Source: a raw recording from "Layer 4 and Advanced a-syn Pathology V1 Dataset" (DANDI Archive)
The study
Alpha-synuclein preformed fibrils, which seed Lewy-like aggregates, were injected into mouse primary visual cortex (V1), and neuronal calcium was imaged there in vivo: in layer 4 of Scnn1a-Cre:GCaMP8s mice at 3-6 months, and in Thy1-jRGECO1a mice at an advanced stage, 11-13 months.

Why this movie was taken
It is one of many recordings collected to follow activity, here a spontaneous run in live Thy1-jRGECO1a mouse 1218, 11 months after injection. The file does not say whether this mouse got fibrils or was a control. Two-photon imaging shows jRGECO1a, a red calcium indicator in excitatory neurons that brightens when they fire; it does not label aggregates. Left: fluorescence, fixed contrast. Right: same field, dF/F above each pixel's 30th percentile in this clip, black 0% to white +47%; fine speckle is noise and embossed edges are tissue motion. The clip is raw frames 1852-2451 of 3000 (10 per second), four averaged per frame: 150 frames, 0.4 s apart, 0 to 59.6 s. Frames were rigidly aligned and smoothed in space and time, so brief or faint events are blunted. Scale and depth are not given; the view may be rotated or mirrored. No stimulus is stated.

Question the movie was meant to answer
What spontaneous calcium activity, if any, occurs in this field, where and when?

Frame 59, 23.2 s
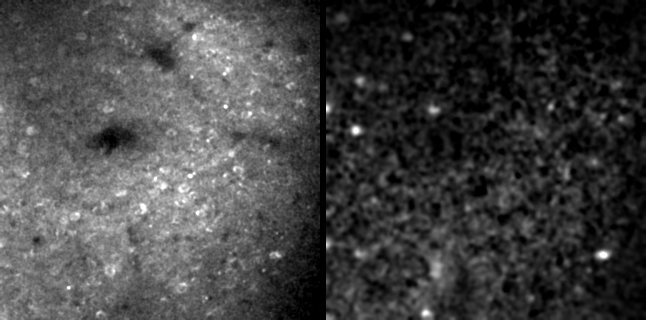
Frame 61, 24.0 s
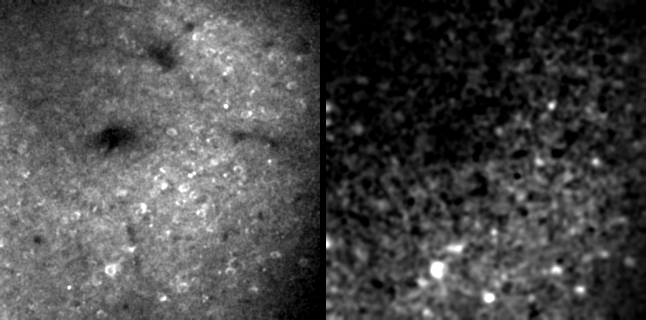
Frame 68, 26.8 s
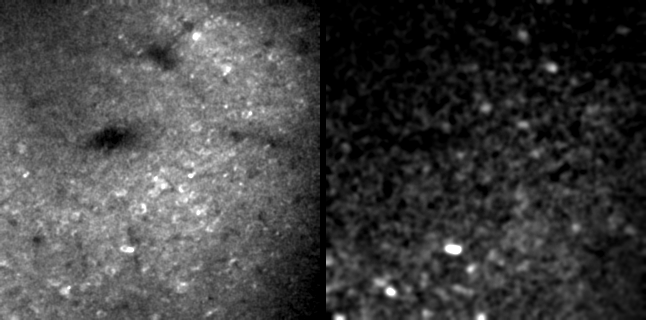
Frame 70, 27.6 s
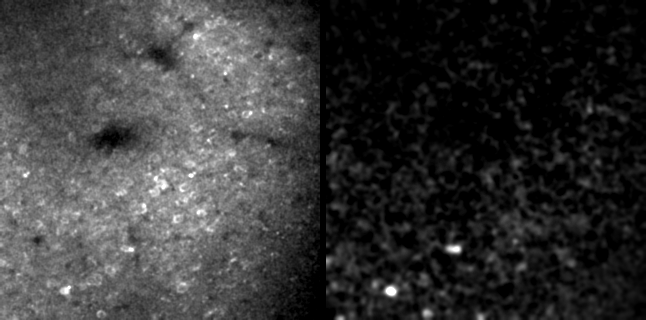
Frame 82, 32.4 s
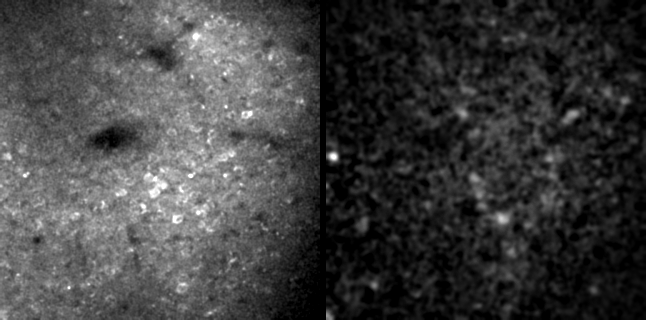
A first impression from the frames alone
Same three-cell brightening order in two episodes, with the last cell outlasting the focal return both times. Seen: large ring, then elongated source, then nearer dot-side soma, in both 23.6-28.8 s and 42.8-45.6 s. Matching dark pits appear in the cluster at 23.6-25.2 s and 42.8-44.0 s, so the tissue was displaced in a similar way each time. The last soma stays strong at 28.8 s and at 45.6 s, after most rings return. Inference: optics may order the first two, but the third could be a neuron that fires at or after the end of movement.

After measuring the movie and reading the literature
One neuron brightens late after two tissue shifts
Three spots in a mouse visual cortex recording brightened in the same peak order during two tissue shifts; the last looks more like nerve-cell activity than a focus change, but other cells kept no clear order and two events are too few to call it a sequence.

The boldest claim kept is small: in one field of one mouse, one soma (C) peaked on the return from displacement in 2 of 2 complete episodes, and tissue state explains its signal poorly. The tests needed to settle it, a z-stack or calcium-insensitive channel and a movement record, cannot be run here.

Three sources brighten during two tissue displacements. A large ring peaks first, an elongated source second, and a soma beside a steady dot last: frames 62, 68, 70, then 108, 111, 113. Added noise almost never changes this. The displaced states are partly alike (correlation 0.52).

Is the last soma only passing through focus? Probably not. In frames outside both episodes that match the rest of the field as well as usual, it is at 0.00-0.15, against 0.62-0.87 at its peaks. It is flat as tissue moves out, bright as it returns, and decays while the field is nearly back. Against this, a regression on tissue state that included the other episode fitted the second event (r 0.70); trained outside both, it still correlates at 0.52 while predicting half the size, and fails in the first (r -0.53). The second peak comes while displacement is still 0.37-0.45. The matching test also lacks an independent positive control: the ring, which I first used, matched only frames of the other episode.

The ring and the dot by the elongated source follow tissue state in time (r about 0.8) but exceed the predicted size. Their shares of displacement and firing are untested.

The order itself carries little weight. Across sources active in both episodes peak times are uncorrelated (rho 0.12, n 28; 0.07, n 37), and 22% of triples keep order against 17% by chance. A farther soma beside the same dot fires second in one episode and first in the other. The late soma lags the ring by 8 frames, then 5. It exceeds 15% in 7 bouts, only 2 of them the late events, and the 6% circular-shift figure ignores its selection from many sources. Averaging and smoothing are about as long as the last gap, and the excerpt ends in a third shift.

Two other movies show no significant preserved order, and none of four opened shows this field.

No paper for the dataset was found. The nearest opened paper treats axial displacement in V1 during locomotion; movement-related firing of V1 excitatory cells is also known. What is left is one cell's timing, twice. It does not establish a sequence or an end-of-movement cell, and says nothing about alpha-synuclein, as the injection group is unknown.

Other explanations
1. C too is a focus effect, in a plane passed only on the return. For: regression fit in 1 of 2 episodes; part displacement at the second peak. Against: C outlasts the return in 2 of 2 and matched frames are dark. About 15%.
2. Movement-offset neuron. For: both largest C events fall there; 6% of circular shifts place C as well (uncorrected for choosing C among 150-200 sources). Against: C exceeds 15% in 7 bouts, of which only 2 are the late ones; the others are frames 1-3 (26%), 31 (16%), 41 (18%), 51-53 (20%) and 103-105 (32%, likely part D). Lag varies. Two events, no movement record. About 10%.
3. Reproducible network sequence. For: three selected peaks in order (1 in 6 by chance for any chosen triple). Against: rank correlation of peak times 0.12 (n 28, p 0.56) and 0.07 (n 37, p 0.68); 22% of triples keep order against 17% expected; D breaks it. About 5%.
4. Spill from the dot or D into C. C is resolved by eye and in a three-source fit, and the dot does not rise with it; D may explain C's bump at 103-105. About 2% for the main events.

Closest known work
Nearest opened: PMC7318612 (passages): axial displacement during locomotion in mouse V1 changes intensity and alters apparent running correlations; same confound, but synapses, with a vessel marker we lack, and it notes boutons suffer more than larger structures.
PMC5030095 (opened, passages): locomotion changes activity of V1 layer 2/3 excitatory neurons, 47% responsive with visual stimulation and 28% in darkness; running was measured there. The passages read do not describe offset cells.
PMC8643497 (opened, passages): PFF-seeded mice, awake two-photon imaging, raised spontaneous activity and synchrony in somatosensory cortex; counts transients from 1 s before to 2 s after whisking as movement-related. Differs in area and indicator; no single-cell order in the passages read.
PMC8376248 (abstract only): repeated spontaneous ensembles in mouse visual cortex; coactivity, not order after displacement.
Left as new: only that this one cell peaked on the return in 2 of 2 shifts.

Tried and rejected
Whole-population peak order: no correlation. Half-height order: weak (rho 0.28, p 0.14). Fixed lag of C: lags differ. Steady cluster cells as positive control for the tissue-state regression: inconsistent (r -0.08 to 0.79), so it is a poor z-estimate. A as positive control by frame matching: withdrawn as circular. So the matched-frame test has no independent case where it correctly detects a focus effect, which weakens it. Sub-pixel dot tracking failed near frames 69-72 and 114, captured by bright C. Circular shift: 6%, uncorrected for selection.
Processing: four-frame averaging and 1-2-1 smoothing blur about 1-2 s, similar to the B-to-C gap of 0.8 s; symmetric smoothing would not reverse a peak order but makes the gap unsure. Rigid alignment (up to 5 px) leaves axial and local shifts. The excerpt is 600 of 3000 raw frames and ends in a shift, so it could hide failures of the order. Traces came from the left panel, not the dF/F panel.

